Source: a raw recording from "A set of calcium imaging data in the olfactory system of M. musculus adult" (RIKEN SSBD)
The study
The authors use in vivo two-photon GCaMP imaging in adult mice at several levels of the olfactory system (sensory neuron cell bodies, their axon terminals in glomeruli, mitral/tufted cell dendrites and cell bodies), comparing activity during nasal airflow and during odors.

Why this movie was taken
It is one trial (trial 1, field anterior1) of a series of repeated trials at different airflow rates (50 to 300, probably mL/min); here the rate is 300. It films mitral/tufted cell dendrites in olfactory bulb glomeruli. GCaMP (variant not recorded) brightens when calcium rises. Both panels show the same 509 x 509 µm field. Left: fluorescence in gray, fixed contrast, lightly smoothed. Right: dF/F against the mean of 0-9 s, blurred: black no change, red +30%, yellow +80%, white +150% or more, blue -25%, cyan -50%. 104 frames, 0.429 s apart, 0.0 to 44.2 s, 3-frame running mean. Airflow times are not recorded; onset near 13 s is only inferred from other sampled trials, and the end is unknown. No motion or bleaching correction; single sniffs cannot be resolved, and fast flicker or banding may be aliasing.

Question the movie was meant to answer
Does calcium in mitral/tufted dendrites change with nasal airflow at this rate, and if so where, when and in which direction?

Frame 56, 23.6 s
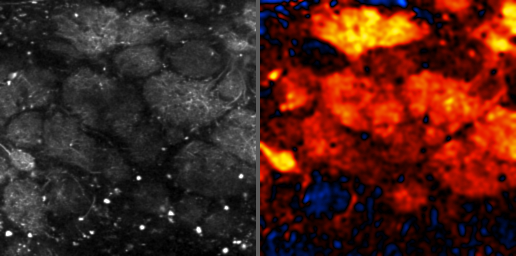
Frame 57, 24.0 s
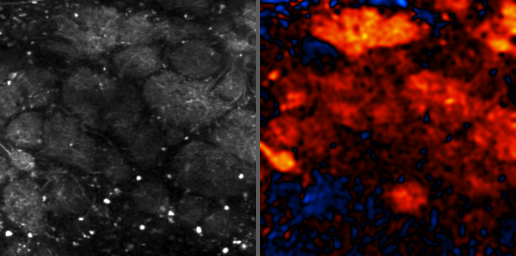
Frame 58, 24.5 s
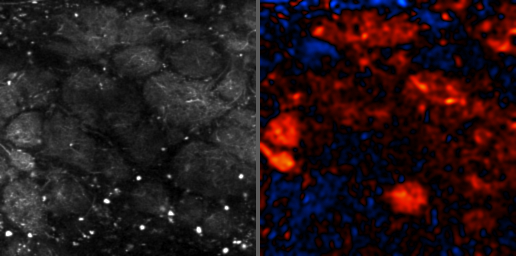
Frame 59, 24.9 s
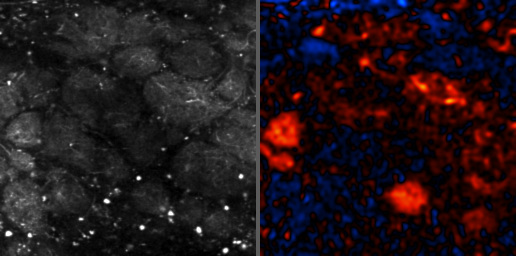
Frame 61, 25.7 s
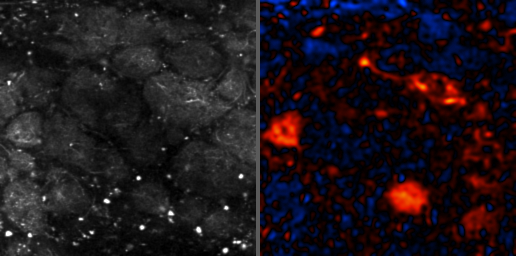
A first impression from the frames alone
One nearly unresponsive glomerulus has a sustained OFF response. Its tufts stay close to baseline during the drive, rise as the others collapse, reach about +45% near 29.6 s and remain raised at the end. The notes record the same rise in three repeat trials. Peaking about 6 s after the fall and lasting about 20 s is slow for simple rebound spiking, so persistent external tufted bursting or a receptor-level after-effect deserves testing.

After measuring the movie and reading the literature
A quiet smell-map unit brightens after airflow
In six of six recordings of one field, a unit of a mouse's smell map that barely responded to air blown through the nose brightened for many seconds once the air-driven activity around it collapsed, more after fast than after slow airflow.

The decisive tests cannot be run here: no movie changes airflow duration or omits the air, and no airflow times, breathing traces or sensory-axon images come with this field. Calling the event an OFF response therefore rests on timing.

What is seen is solid. During late drive the round left-edge glomerulus sits at +4%. As its neighbours collapse near 24 s it rises, peaks at 29.6 s (+68% in the gray panel, +45% on the movie's own scale) and is still raised at the end. The step is 0.54; the largest baseline contrast is 0.02. It occurs in six of six movies opened, and its onset falls within half a second of the neighbours' collapse in four of four at rates 200-300. It is larger in those four (0.45-0.61) than in the two slower ones (0.23 at 100, 0.26 at 50), though not strictly graded.

Processing does not explain it. The running mean blurs time by about 0.4 s; gamma and offset change its size only. In-plane motion is at most 0.3 px, scattered light leaves the rise, and ON glomeruli lose about 90% of their signal in 1.7 s, so the tail is not slow indicator. Dark-tissue texture changes slightly, with no gross loss of focus.

'One glomerulus' is wrong. Of 19 hand-placed regions, four rise afterwards in three of three rate-300 movies and two in each slower movie.

The cause is untested. Release from inhibition fits two bottom glomeruli that are dimmed by strong airflow, rise afterwards, and lose most of the step at rate 50. Three results go against it as a full account. At rate 50 the left-edge glomerulus rises although it is not dimmed and 11 of 11 strongly driven neighbours are quiet, on one trial. Two other regions are dimmed at 50-200 without a matching rise. One bottom glomerulus is still called OFF at 50 by level though not by step. A receptor-level after-effect remains a serious rival; tufted bursting cannot be judged at 2.3 Hz.

The nearest paper opened, PMC13066794, reports persistent OFF responses, anticorrelated with ON responses, in mouse mitral/tufted glomeruli after odors; PMC3578271 counted 2% OFF glomerular regions. What is left as new is airflow as the stimulus and dependence on fast against slow flow, in one field. The probable source paper (Iwata et al. 2017) could not be read and may plot these trials. I rate this a repeatable new case of a known kind.

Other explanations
1. Receptor-level after-effect: A's sensory neurons are inhibited by airflow or trace odor in it and rebound, or odor, humidity or temperature lingers. About 30%. For: glomerulus-wide, slow, restricted to few glomeruli, present at rate 50 with quiet neighbours and no dimming of A. Against: C and D track dimming. No axon recording; not excluded.
2. Change in breathing, sniffing or arousal after the air ends. About 13%. For: no breathing trace, preparation unknown. Against: at 26-30 s most regions sit near baseline, so it would have to act on few glomeruli.
3. Fixed delay after onset rather than offset. About 7%. Against: coincides with ON collapse at 200-300. Decisive duration test not available; the later onset at 50 is unexplained.
4. External tufted bursting or a neuromodulatory tail: could be the slow phase of any of the above; untestable at 2.3 Hz.
5. Processing or imaging artefact. About 3%. The 3-frame running mean smears timing by about 0.4 s but cannot make a 10-20 s rise. Gamma, clipping and unsubtracted offset change its size (0.45 or 0.68), not its presence in both panels. Scattered light may explain A's onset bump, not its later rise. These are display movies, not raw data, from one field; the series shown may be selected.

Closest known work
Nearest, opened in passages: PMC13066794. Same: mitral/tufted dendrites in mouse glomeruli, two-photon GCaMP6f, OFF ensembles anticorrelated with ON, patterns lasting several seconds and longer with repeats, release from inhibition proposed. Differs: 5 s odors, awake mice. Left as new: airflow as the stimulus, larger after fast than slow flow, in one field.
PMC3578271 (opened, passages): 2% of responding glomerular regions were odor OFF; juxtaglomerular OFF cells shift with stimulus duration; 4/7 inhibited cells rebound. Differs: odor, mostly juxtaglomerular cells.
PMC8059884 (opened, passages): mitral/tufted suppression nearly always comes with reduced glutamate signal, which supports an input-level rival. Differs: odor; no OFF result found.
PMC11908152 (opened, passages): glomeruli suppressed more at higher odor concentration; no OFF result found.
PMC8691435 (opened, passages): clean airflow excites some honey bee glomeruli and inhibits others; no match for offset terms.
PMC13116878 (opened, passages): airflow drives basal glomerular activity; no OFF result found.
PMC5719977 (opened, passages): background odor adaptation; no OFF result found.
PMC3027679 (not opened): nasal flow rate reshapes odor responses in rat.

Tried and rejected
Motion and duplicated frames, neighbour light, slow indicator decay and gross focus change do not produce the rise. Uniqueness of A rejected: 4 of 19 regions at 300, 2 of 19 at lower rates. A single field-wide release signal rejected as sufficient: E and F dimmed without an OFF call, A rises at 50 undimmed. A strictly monotonic rate effect rejected: 50 is at least as large as 100. An inverted after-image over the whole map is not claimed: F and the bottom-left region do not follow it. First multi-trial script failed on array shape and was rerun. Not testable: airflow duration, no-air trials, sensory axons, blockers, breathing, other animals.

